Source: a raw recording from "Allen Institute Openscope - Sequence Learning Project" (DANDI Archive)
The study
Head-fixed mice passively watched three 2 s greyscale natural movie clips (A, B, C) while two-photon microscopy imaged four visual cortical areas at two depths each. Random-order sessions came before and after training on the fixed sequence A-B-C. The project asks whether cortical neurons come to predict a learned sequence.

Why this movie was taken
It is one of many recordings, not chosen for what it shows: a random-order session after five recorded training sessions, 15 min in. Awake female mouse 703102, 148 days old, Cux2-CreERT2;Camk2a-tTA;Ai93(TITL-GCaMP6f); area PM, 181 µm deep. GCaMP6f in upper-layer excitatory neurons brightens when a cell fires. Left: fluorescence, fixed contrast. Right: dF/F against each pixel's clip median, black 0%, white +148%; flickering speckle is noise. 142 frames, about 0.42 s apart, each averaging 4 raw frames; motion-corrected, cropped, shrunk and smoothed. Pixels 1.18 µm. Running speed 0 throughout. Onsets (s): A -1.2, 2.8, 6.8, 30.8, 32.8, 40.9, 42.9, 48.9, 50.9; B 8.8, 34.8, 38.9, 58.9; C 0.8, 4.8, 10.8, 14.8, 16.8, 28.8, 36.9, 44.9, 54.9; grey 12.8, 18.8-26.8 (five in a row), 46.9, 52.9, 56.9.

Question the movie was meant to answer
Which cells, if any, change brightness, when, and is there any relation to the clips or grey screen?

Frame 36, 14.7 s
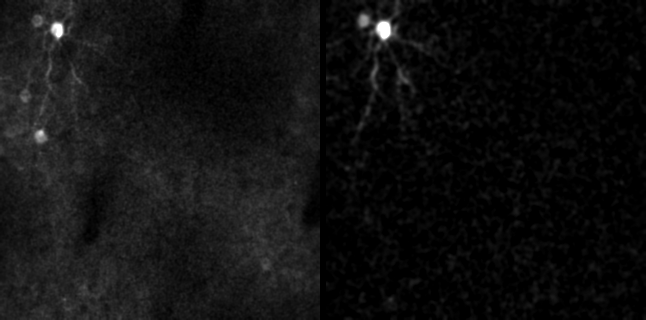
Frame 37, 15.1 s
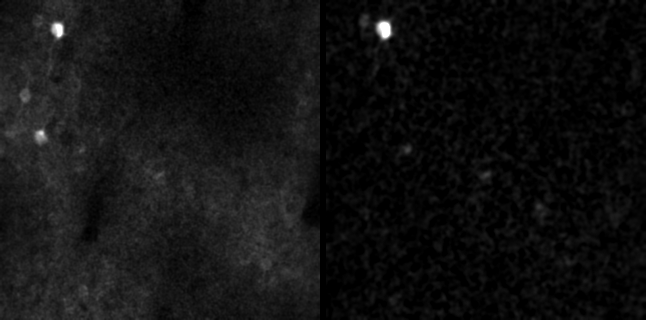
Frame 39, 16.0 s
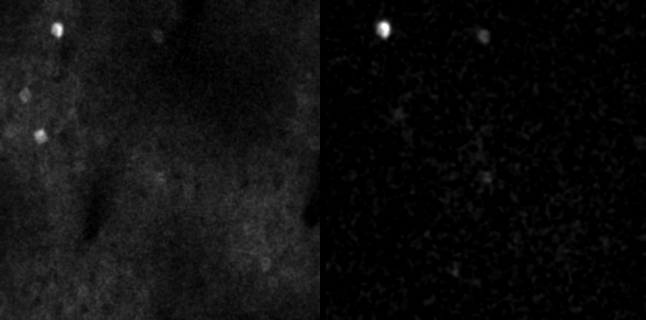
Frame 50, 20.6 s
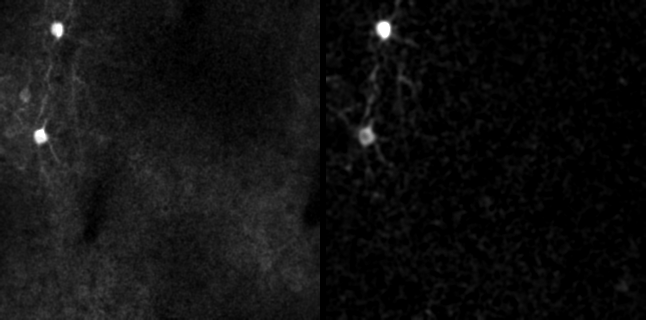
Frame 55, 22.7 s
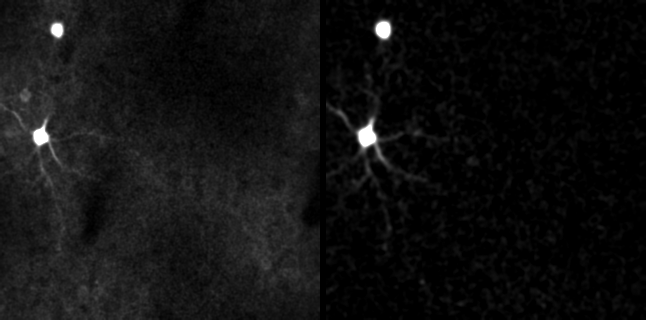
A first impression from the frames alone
Whole-arbor bursting confined to two neurons, every episode starting in grey. Frames: only these two cells light much of their dendritic tree (14.7, 20.6, 21.9, 22.7 and 27.8 s). No such burst starts during a clip, the lower cell can burst without the upper one (27.8 s), and the last two greys evoke none. Other active cells show a soma with at most a short stub. Inference: release from clip-driven inhibition, an intrinsically bursty cell type, or abnormal excitability from indicator load. Five clustered episodes do not exclude chance.

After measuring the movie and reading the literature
Two neurons burst only during the blank screen
In two one-minute recordings of one mouse on consecutive days, all 13 bursts detected in two unusually bright neurons began while the screen was blank, although many blank periods passed without a burst and the cause is untested.

Needed tests not possible here come first: whole-session rates, pupil and face data, clip luminance and a pre-training session. The claim is limited to two cells, one mouse and two minutes.

Do two bright neurons in this PM field burst only when the screen is blank? In the main movie, yes. Dendrite traces show strong events at 13.5-15.1 and 19.8-22.3 s in the upper cell, and 20.2-23.1, 27.4-28.6 and weakly 48 s in the lower. All begin in grey. The lower cell can burst alone. Soma onsets are 5 of 5 in grey, but this minute alone is weak evidence (both cells p 0.028; upper alone 0.127), because of one 10 s grey block.

The useful test is the next day. The same cells are recognised from position and vessels. With another random order, 8 of 8 onsets are in grey (p 0.014): six in the upper cell and two in the lower, which is not significant alone (p 0.19). Over both days 13 of 13 onsets are in grey (p 0.0004), and 11 of 11 at a stricter threshold. Grey is permissive rather than sufficient: each cell fails in 3 of 5 grey blocks in the main movie, and in 2 of 8 (upper) and 6 of 8 (lower) next day. Dendritic lighting next day is faint (under 5% of baseline, against over 20%), so the whole-arbor part is firm for one day only.

A training minute without grey shows no onset in either cell. This supports the finding but is limited by display clipping and would miss small bursts.

The rest of the field does not behave this way: 21% and 14% of other onsets are in grey, below its share of time, and no other cell with at least three onsets is grey-only. Light leakage and motion are excluded by stable brightness and shifts. Averaging four frames limits timing to 0.42 s; no projection is involved.

The best reading is that the clips suppress these cells, or the static screen drives them. Bursts deep within the long grey argue against a simple response to clip end. Inhibition is inferred, and arousal or eye state remains possible. Slow decay and bright somata suggest heavy indicator load, which may explain the visible arbor; this genotype shows rare epileptiform events.

Stimulus-suppressed neurons active in grey are known in mouse visual cortex (STIM-OFF clusters), and sensory-evoked inhibition of non-coding layer 2/3 cells is known in barrel cortex. What is left is a striking, two-day example in PM under natural clips.

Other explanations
1. Arousal, pupil or eye state changing in grey, not vision itself: about 20%. For: pupil and face unavailable, variable slow latency, frequent failures. Against: running 0 in the main movie and in the same-mouse movies; other cells do not favour grey (21% and 14% of onsets vs 31% and 36% of frames).
2. Abnormal excitability from indicator load as the cause: about 10%. For: bright filled somata, slow decay, epileptiform events in 1 of 7 Cux2;Camk2a-tTA;Ai93 mice. Against: only these cells burst and not always together; it does not by itself explain the link to the screen. It may explain the visible arbor and be combined with the main explanation.
3. Chance clustering: about 4%. For: few events, main-movie p 0.03-0.13, two minutes of data. Against: next-day replication.
4. Learned-sequence or omission signal: about 5%. For: five training sessions. Against: random order, bursts deep into five greys in a row. No pre-training movie to test it.
5. Monitor light, motion, display, projection or excerpt artefact: about 1%. Single plane, no projection; 4-frame averaging only blurs timing to 0.42 s, the median baseline and fixed contrast cannot lock bursts to grey, and brightness and shift are stable. Excerpting to one minute could select a lucky stretch; this is covered by rival 3.

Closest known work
Nearest: PMC12094227 (opened in passages), Neuropixels in mouse visual cortex; STIM-OFF clusters 4 and 5 are suppressed during images and rise, step-like or gradually, in the grey interval and omissions. Same: activity held down by stimuli and raised in grey. Differs: spiking units in a task with images. What is left as new: the same two bright layer 2/3 cells in PM on two days, natural movie clips, with bursts lighting the arbor strongly on one of the days.
PMC7616379 (opened in passages): non-coding barrel cortex neurons suppressed by sensory-evoked inhibition. Same as the mechanism inferred here; different area, and mechanism not tested here.
PMC5604087 (opened in passages): epileptiform events in GCaMP6 lines, 1 of 7 mice of this genotype. Same genotype; different event type as far as read.
PMC10849505 (opened in passages): V1 layer 2/3 sequence learning; temporally specific activity in grey periods, 1 of 107 B-responsive cells omission-only. Different area and stimuli.
PMC5946730 (opened in passages): grey, darkness and locomotion effects by cell type; no matching case in the passages read.

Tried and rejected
Corrections to my first version: (a) 12 of 12 onsets came from a partly hand-taken list; the automatic count is 13 of 13 at 3-3.5 sd, 12 at 4 and 11 at 5. (b) I said the upper cell's onsets did not change with threshold; true for the main movie, but next day they fall from 6 to 4, all in grey. (c) 'Whole-arbor' is firm for the main movie only.
Measurements against or weak: in a check, raw rise frames gave upper p 0.08 (main) and lower p 0.12-0.19 (next day), and one of the upper cell's 10 rise frames next day fell at B+0.0 (16.83 s); it continues a rise begun at 16.41 s in grey, so is not a new onset. The 5 sd pipeline of a check found 0 lower-cell onsets next day, using a smaller disk; the 6 px disk gives 2. Another next-day cell (y173, x284) has 2 of 2 rises in grey, so the two cells may not be entirely alone.
A mean-image dendrite mask gave z 4-9 events in the training movie at 14.3, 26.5, 50.5 and 56.4 s, which would have been clip bursts. Difference images show a bright neighbour (y155, x5) entering that mask, and the mask also missed the next-day burst; a mask moved from the main movie gives max z 2.8. Ring measures in the training movie were noisy.
The training control is limited: 6 days earlier, lower soma clipped at the display maximum, and its dendritic noise (9-14 units) would catch main-size bursts (400+) but miss lower-cell bursts as small as next day's (20 units).
Mouse 703100 (LM, running) has bright slow cells, one with 2 of 4 onsets in grey and others with 0, so bright slow cells are not generally grey-only.

